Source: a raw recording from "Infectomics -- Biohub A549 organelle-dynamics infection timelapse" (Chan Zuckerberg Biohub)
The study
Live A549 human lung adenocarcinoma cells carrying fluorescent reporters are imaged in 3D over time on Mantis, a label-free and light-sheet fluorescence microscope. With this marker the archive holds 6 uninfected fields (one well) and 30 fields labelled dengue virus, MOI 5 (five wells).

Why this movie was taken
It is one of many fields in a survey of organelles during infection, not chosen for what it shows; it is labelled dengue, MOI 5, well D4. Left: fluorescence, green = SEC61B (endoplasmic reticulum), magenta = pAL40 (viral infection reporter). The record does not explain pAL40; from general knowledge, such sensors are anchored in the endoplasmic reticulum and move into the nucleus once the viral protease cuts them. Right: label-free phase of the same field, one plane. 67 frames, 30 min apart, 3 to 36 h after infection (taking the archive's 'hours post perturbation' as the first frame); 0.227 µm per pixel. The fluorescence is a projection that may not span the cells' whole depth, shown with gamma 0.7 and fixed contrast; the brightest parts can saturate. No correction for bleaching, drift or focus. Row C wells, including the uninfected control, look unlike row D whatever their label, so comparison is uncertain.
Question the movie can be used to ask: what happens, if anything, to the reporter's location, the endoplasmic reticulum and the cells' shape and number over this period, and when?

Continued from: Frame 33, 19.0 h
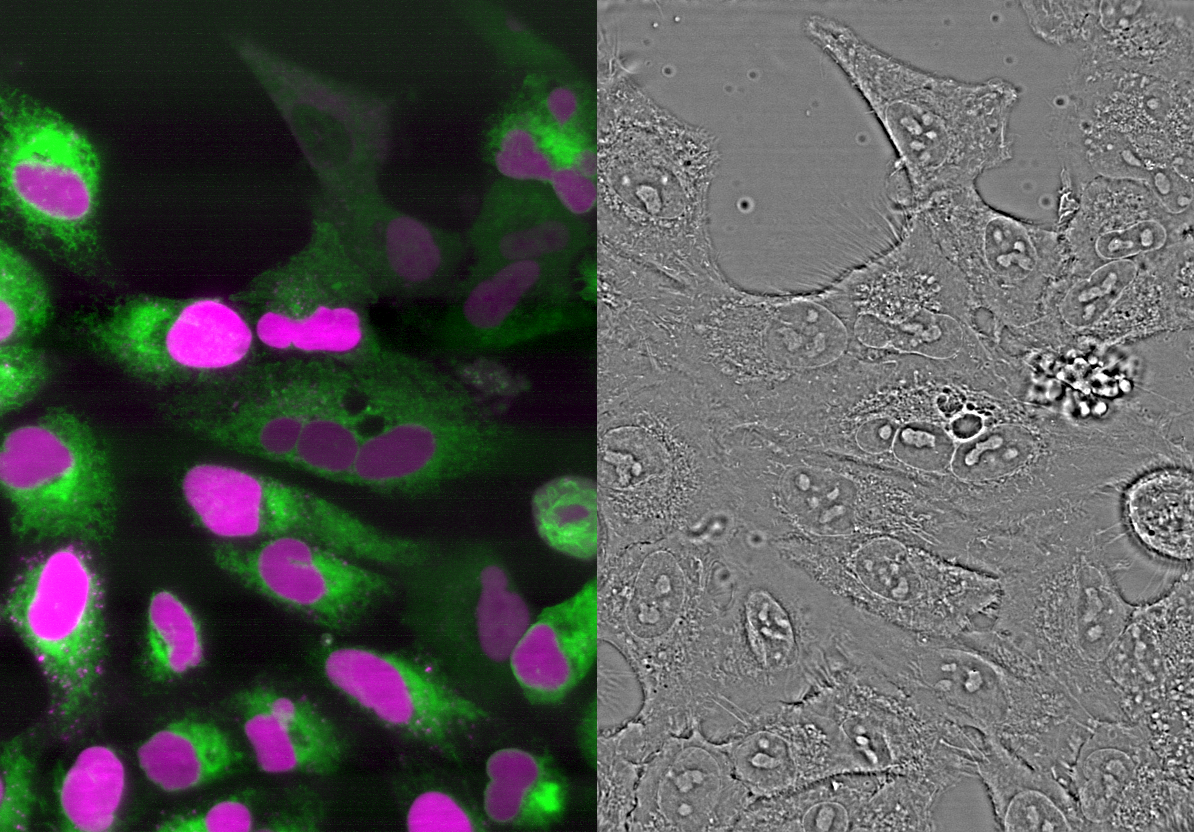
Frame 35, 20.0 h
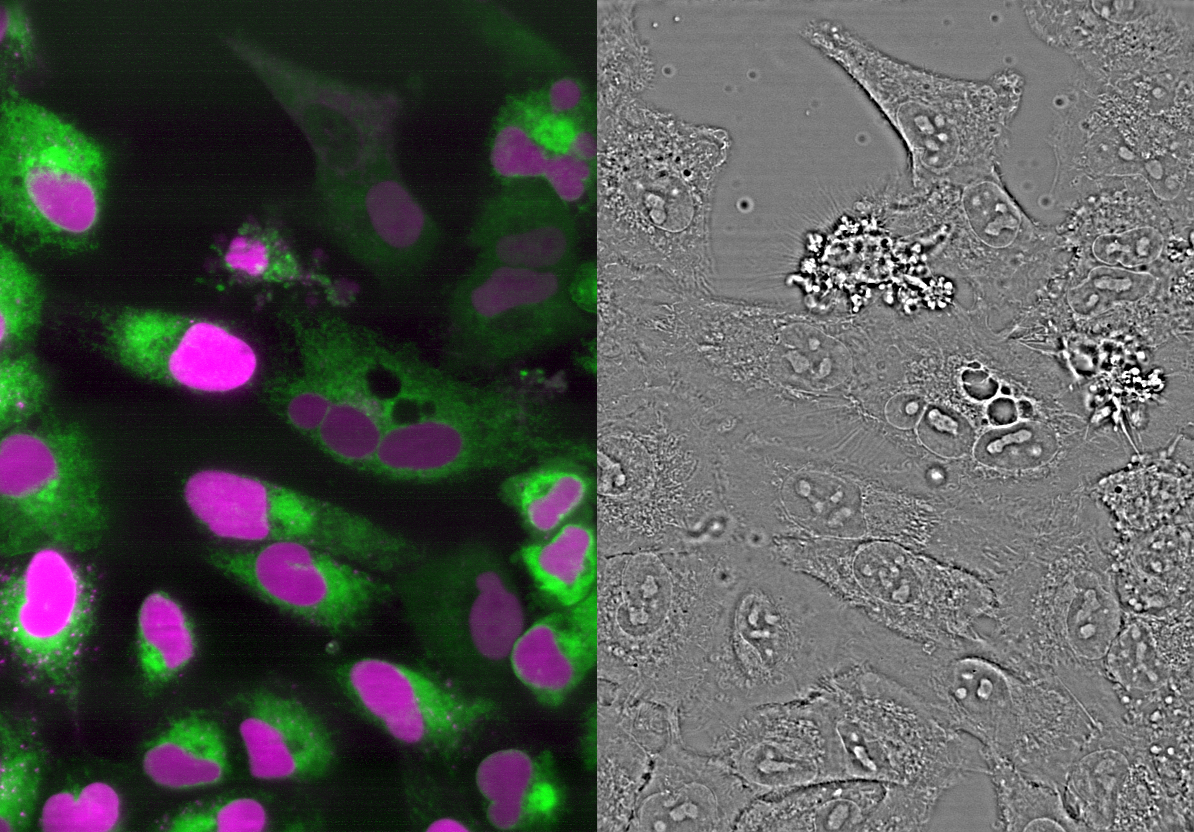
A second A549 cell dies, this time one of the strong pAL40 pair. Its lobed nucleus is intact at 19 h; by 19.5 h the cell has collapsed into phase-dense blebs, with SEC61B in separate globules and pAL40 reduced to a small bright fragment. By 20 h a compact pAL40 mass sits among the remnants, probably condensed nuclear material settling or moving back into the imaged depth. This again suggests apoptosis, and two nearby deaths within about an hour make a shared stress, including infection, more plausible. Yet the reporter was already nuclear, and the partner survives with an equally bright nucleus, so nuclear pAL40 alone does not predict death.

The dome at the right edge was mitotic: two small daughters appear at 19.5 h, and by 20 h SEC61B surrounds their new, pAL40-filled nuclei. Division therefore continues alongside death.

The large central cell extends ER toward the vacated space, while its vacuoles enlarge and persist, favouring sustained vacuolation over brief macropinocytosis. The lower dim cell's nucleus brightens a little further, leaving the upper dim cell as the one clear cell with an unfilled nucleus. Peripheral ER stays reticular, with SEC61B dense beside several nuclei.

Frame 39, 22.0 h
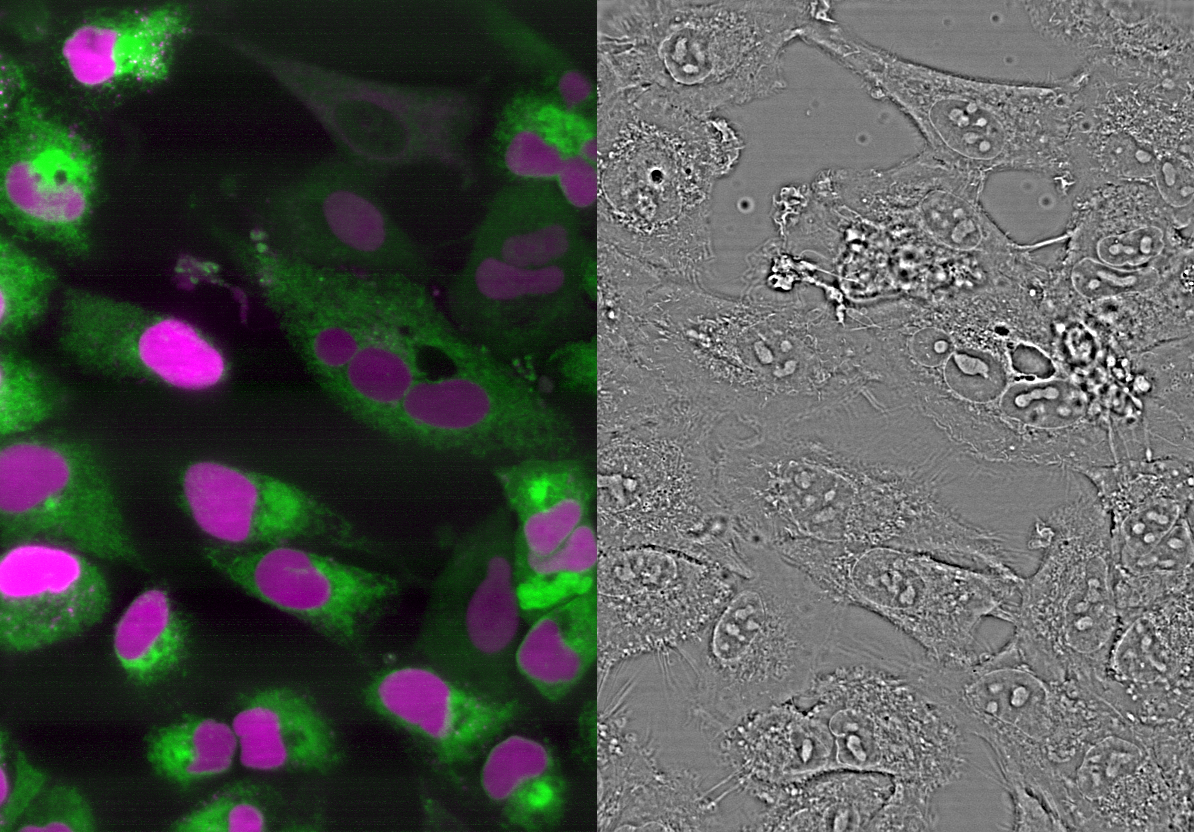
The second dead cell breaks down while its living neighbours move into its place. Its compact pAL40 mass persists through 20.5 h and fades by 21.5 h, while the phase-dense remains draw into branched arms and then lie lower or over neighbouring cells. Late membrane rupture would release reporter, though movement out of the imaged depth could look similar. The nearest dim cell spreads a lamella beside the remains, and the large central cell extends ER toward them; engulfment is possible but not shown.

The strong pAL40 survivor disperses its dense juxtanuclear ER without collapsing. In the puncta-rich cell at the lower left, the nucleus turns as the cell spreads and pAL40 puncta become less prominent. Already bright nuclei show no convincing new shift.

The large cell's vacuoles consolidate to one main cavity by 21.5 h, so enlargement is not steady. At the upper left, ER gathers around small vacuoles pressed into a nucleus, forming a dense patch by 22 h. Dengue-linked remodelling or ordinary crowding could cause this.

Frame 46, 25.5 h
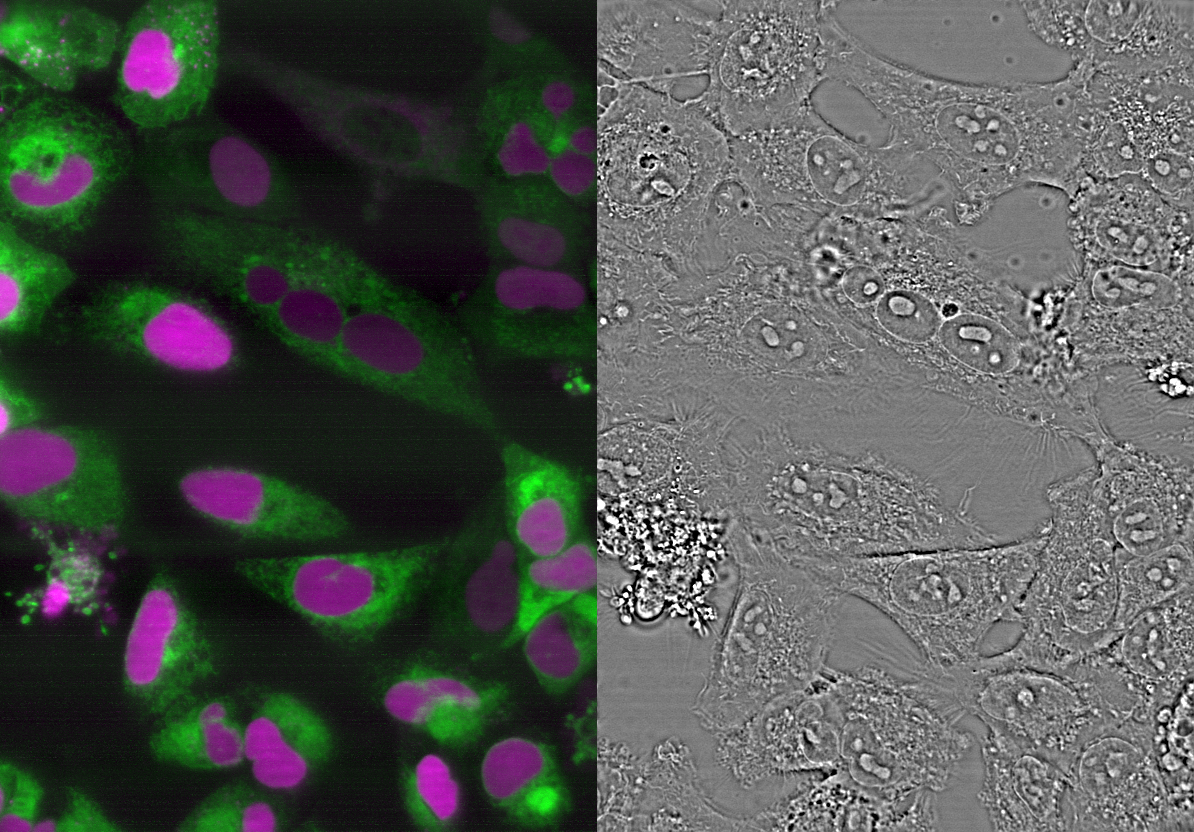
A third A549 cell dies, again by rapid fragmentation. The left-hand cell that converted late, at 13 to 14 h, draws in around its very bright, bean-shaped nucleus by 24 h, then within 30 minutes becomes phase-dense blebs with SEC61B in globules, probably apoptosis. Its pAL40 mass is absent from the projection at 25 h but back at 25.5 h, so remains do move out of the imaged depth. Death follows its reporter shift by about 10.5 h. That is compatible with infection but not proof, since cells that converted hours earlier survive with filled nuclei.

At the bottom edge, a dome at 22.5 h gives way to an elongated, pAL40-filled cell, then one with a bright nucleus, probably mitotic exit. If so, a cell whose reporter is already cleaved can still divide.

The large central cell's main cavity shrinks to a small, dark remnant, so my 20 h reading of sustained vacuolation was too strong. The upper-left cell's dense ER patch opens into reticular ER around a vacuole-containing centre, its nucleus curving alongside, so that patch was reversible. The upper dim cell still keeps an unfilled nucleus, and I see no clear new ER-to-nucleus shift.

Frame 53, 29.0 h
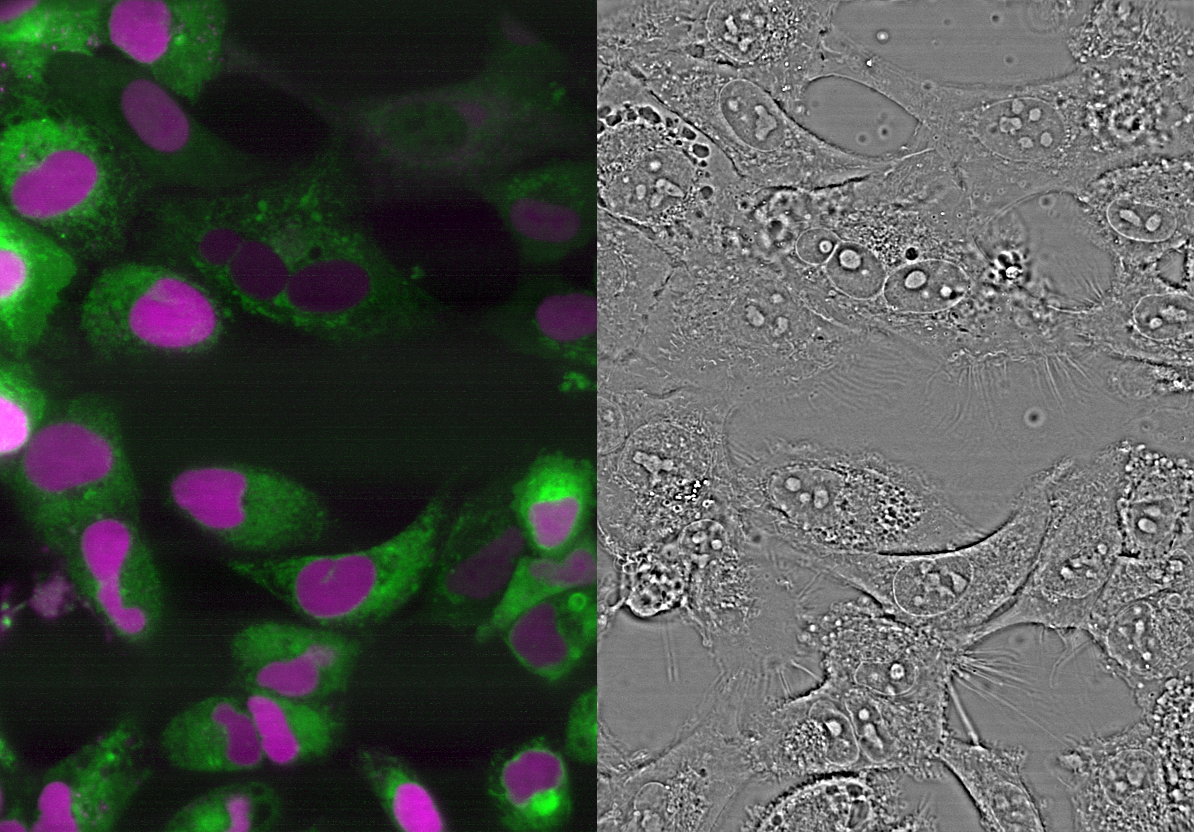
Death reaches the upper right, where one cell with a lobed nucleus, or perhaps two touching cells, keeps pAL40-filled nuclear profiles at 26 h but is phase-dense blebs with SEC61B globules by 26.5 h. This again suggests apoptosis. These nuclei were only moderately bright, and brighter cells survive, so nuclear pAL40 intensity still does not predict death.

The lower-left remains contract by 26 h, then lose reporter, probably through degradation, leakage or movement out of depth. The neighbouring cell spreads against them while its rod-shaped nucleus narrows at the waist by 27 h and becomes a strung-out set of lobes. Squeezing during migration could do this; the envelope still holds pAL40, so this is not mitotic breakdown.

Another lower cell flattens, then pulls toward the adjacent pair, leaving long retraction fibres. Vacuolation now appears in more than one cell: a cell cut off by the bottom edge is crowded with coarse vacuoles from 25.5 to 27.5 h and much less so by 29 h, and a row of vacuoles lines the margin of the upper-left cell as its curved nucleus relaxes to an oval. In the large central cell, SEC61B becomes coarser and more punctate, possibly early ER remodelling, though thinning could contribute. I see no new ER-to-nucleus shift.

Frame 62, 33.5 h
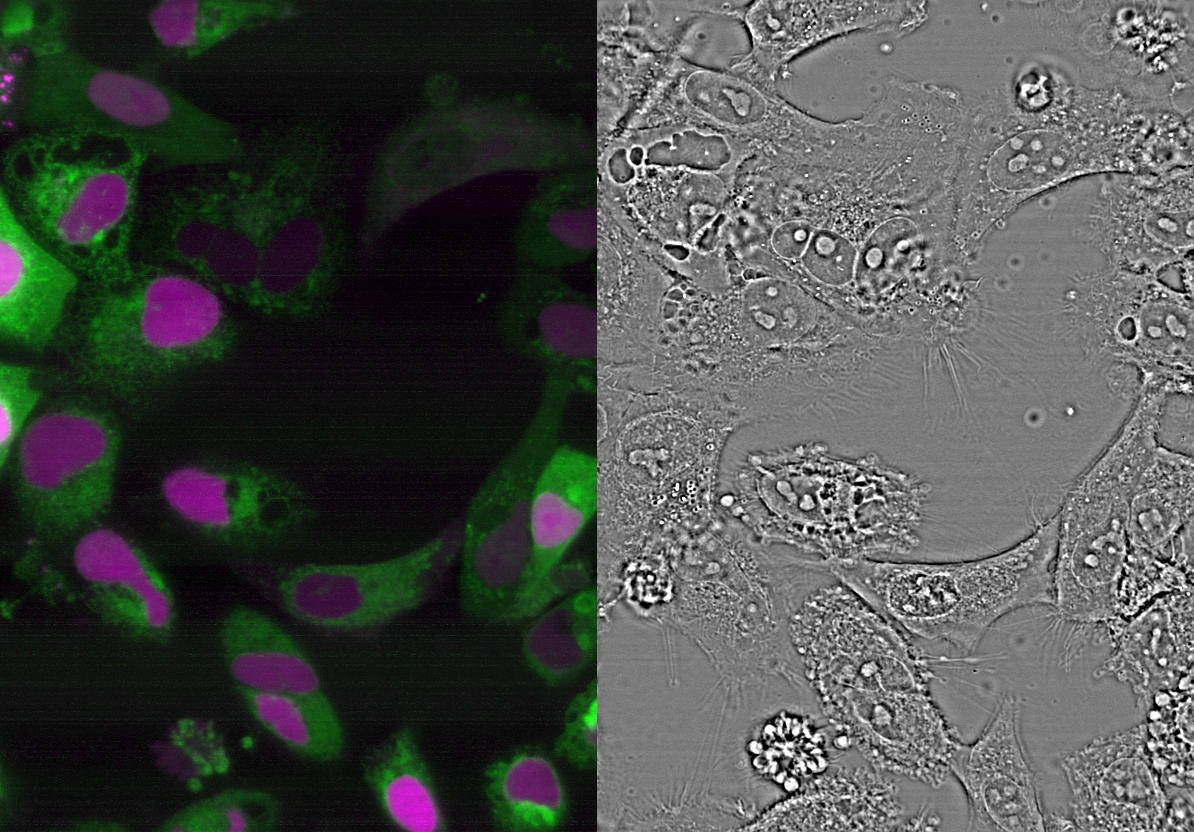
Vacuolation spreads to several interphase cells, the clearest ER change so far. In the cell above the spindle-shaped cell, ER that looked nearly continuous at 29 h gains holes by 30 h, which enlarge until SEC61B remains as strands between cavities and a dense patch against an indented, pAL40-filled nucleus. The upper-left cell develops very large vacuoles, so the recovery I noted at 25.5 h did not last, and the strong pAL40 survivor grows a fringe of small vacuoles by 32.5 h. Swollen ER cisternae or endolysosomal vacuoles pushing ER aside would both leave SEC61B-lined holes. All three had pAL40-filled nuclei for many hours beforehand, so infection-linked stress is plausible, but many equally converted neighbours lack this foam.

Two more cells die. One at the upper-right corner begins to bleb at 30 h and is a phase-dense cluster by 30.5 h. The dimmer-nucleus member of the lower pair, intact at 31 h, is blebbing by 31.5 h, then SEC61B globules and a faint pAL40 mass by 32 h. Both are probably apoptotic. The surviving cells close together into an elongated group.

The spindle cell's nuclear pAL40 falls to about a third between 30 and 33.5 h while the foamy cell's stays bright, suggesting loss or turnover, although depth could contribute. I see no new ER-to-nucleus shift.

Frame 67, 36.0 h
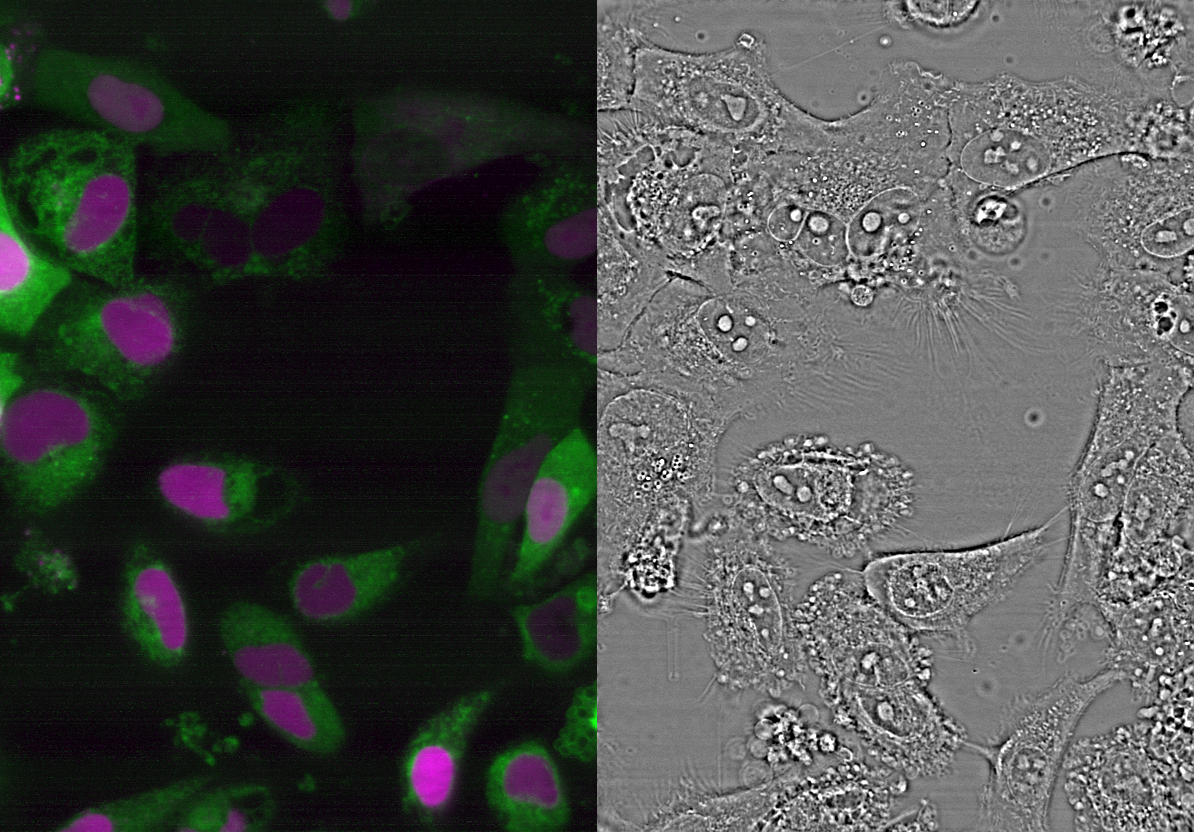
The vacuolated cells now diverge, so the foam is not a one-way state. In the upper-left cell the largest phase-visible vacuoles shrink stepwise, SEC61B-positive ER becomes more continuous though still holed, and the indented nucleus smooths, suggesting relief of pressure. The strong pAL40 survivor also loses its fringe of small vacuoles. In the foamy cell, smaller holes give way to one main cavity by about 35 h, probably through fusion, with dense ER still wedged against its nucleus. Reversibility favours dynamic vesicles, though neither their identity nor a viral cause is shown.

The spindle cell retracts its pAL40-bearing, SEC61B-poor lamella by 35.5 h and becomes compact. The lower-left cell's waisted nucleus straightens into a rod, so that constriction was reversible deformation rather than fragmentation. The dead cell's faint pAL40 mass is gone by 34.5 h.

A cell at the top edge rounds by 36 h, possibly for mitosis. No new ER-to-nucleus shift appears, because there is almost nothing left to move: nearly every attached cell ends with pAL40 in its nucleus and little over its ER. The upper dim cell is the exception, its nucleus still unfilled 28 h after the division that formed it. Scattered deaths and continuing migration complete the picture.

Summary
A549 cells share one ER–nuclear envelope membrane system, where dengue makes and cuts its polyprotein. SEC61B marks that ER; pAL40 probably reports viral protease by moving from ER to nucleus. At 3 h pAL40 lies over the ER and in puncta, with diffuse signal already in many nuclei. From about 8 h, non-dividing cells gain nuclear and lose ER reporter. Nuclei hold about a quarter of the pAL40 signal at 3–6 h, half by 11 h and four fifths from 17 h on. Two cells convert late (13–15 h) and the lower dim cell later still (16–20 h); its probable sister never converts. Divisions dominate from 6 to 11 h and continue to at least 20 h, with soluble reporter dispersing at envelope breakdown and returning to daughter nuclei. From 19 h at least six cells fragment, probably by apoptosis, while survivors migrate and several form vacuoles. By 36 h a cell-free gap has opened and debris remains, yet many attached cells keep pAL40-filled nuclei.

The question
Largely answered for the reporter. The shift is gradual, nearly field-wide and over by about 17 h. It matches an ER-anchored dengue sensor in U2OS cells, which began to move at about 8 h and reached half-maximum near 14 h, with no rise in mock cells (PMC9640912). A field from well D3 shifts on the same schedule. One from D2, labelled dengue but perhaps uninfected, keeps its nuclear share at roughly 0.3–0.5, and neither row C field examined (one uninfected) gains lasting nuclear signal. Protease cleavage is therefore likely, but the doubtful D2 label, early leakage and lack of a matched control prevent proof.

SEC61B looks denser beside several nuclei by 14–20 h, but ER unevenness varies as much in the D2 field, so this is not specific. Foam appears in several converted cells after 25 h and partly reverses. Foam and fragmenting cells also appear late in D3 but not in the D2 frames viewed, where only isolated large vacuoles occur. Cell number in view peaks around 20–25 h, then falls through death and probably migration. Nuclear reporter precedes the deaths that can be followed but does not predict which cells die.

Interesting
The dim sisters born at 8 h diverge: one fills its nucleus from 16 h, the other stays dark to 36 h. A leaked pool should be shared at division, so the difference suggests infection or protease activity starting in only one. I am confident of the contrast; the sister relation is probable. Stain both for viral antigen after imaging.

Nuclear pAL40 disperses at mitosis and refills daughter nuclei within about 30 minutes (10–11 h). Cells could therefore inherit an old protease signal through division. I am confident of the movement, not of its origin. Photoconvert the nuclear pool before mitosis, and compare an uncleavable reporter and a protease inhibitor.

Nucleoli look irregular or elongated at 14–20 h, but in the large multilobed cell they become compact spheres by 36 h. This could mean reduced ribosomal RNA synthesis. Confidence is low to moderate, because some nucleoli are round in the unshifted D2 field too, and the spindle cell's stay irregular. Stain fibrillarin and nascent RNA alongside viral antigen in infected and mock cells.

Vacuoles press into nuclei, then shrink or merge (12–25.5 h, 33.5–36 h). Early ones near ruffles resemble macropinosomes; later foam may be swollen ER or endolysosomes. Reversibility is clear, identity is not. Combine dextran uptake, LAMP1 and an ER-lumen marker with electron microscopy, and score viral antigen.

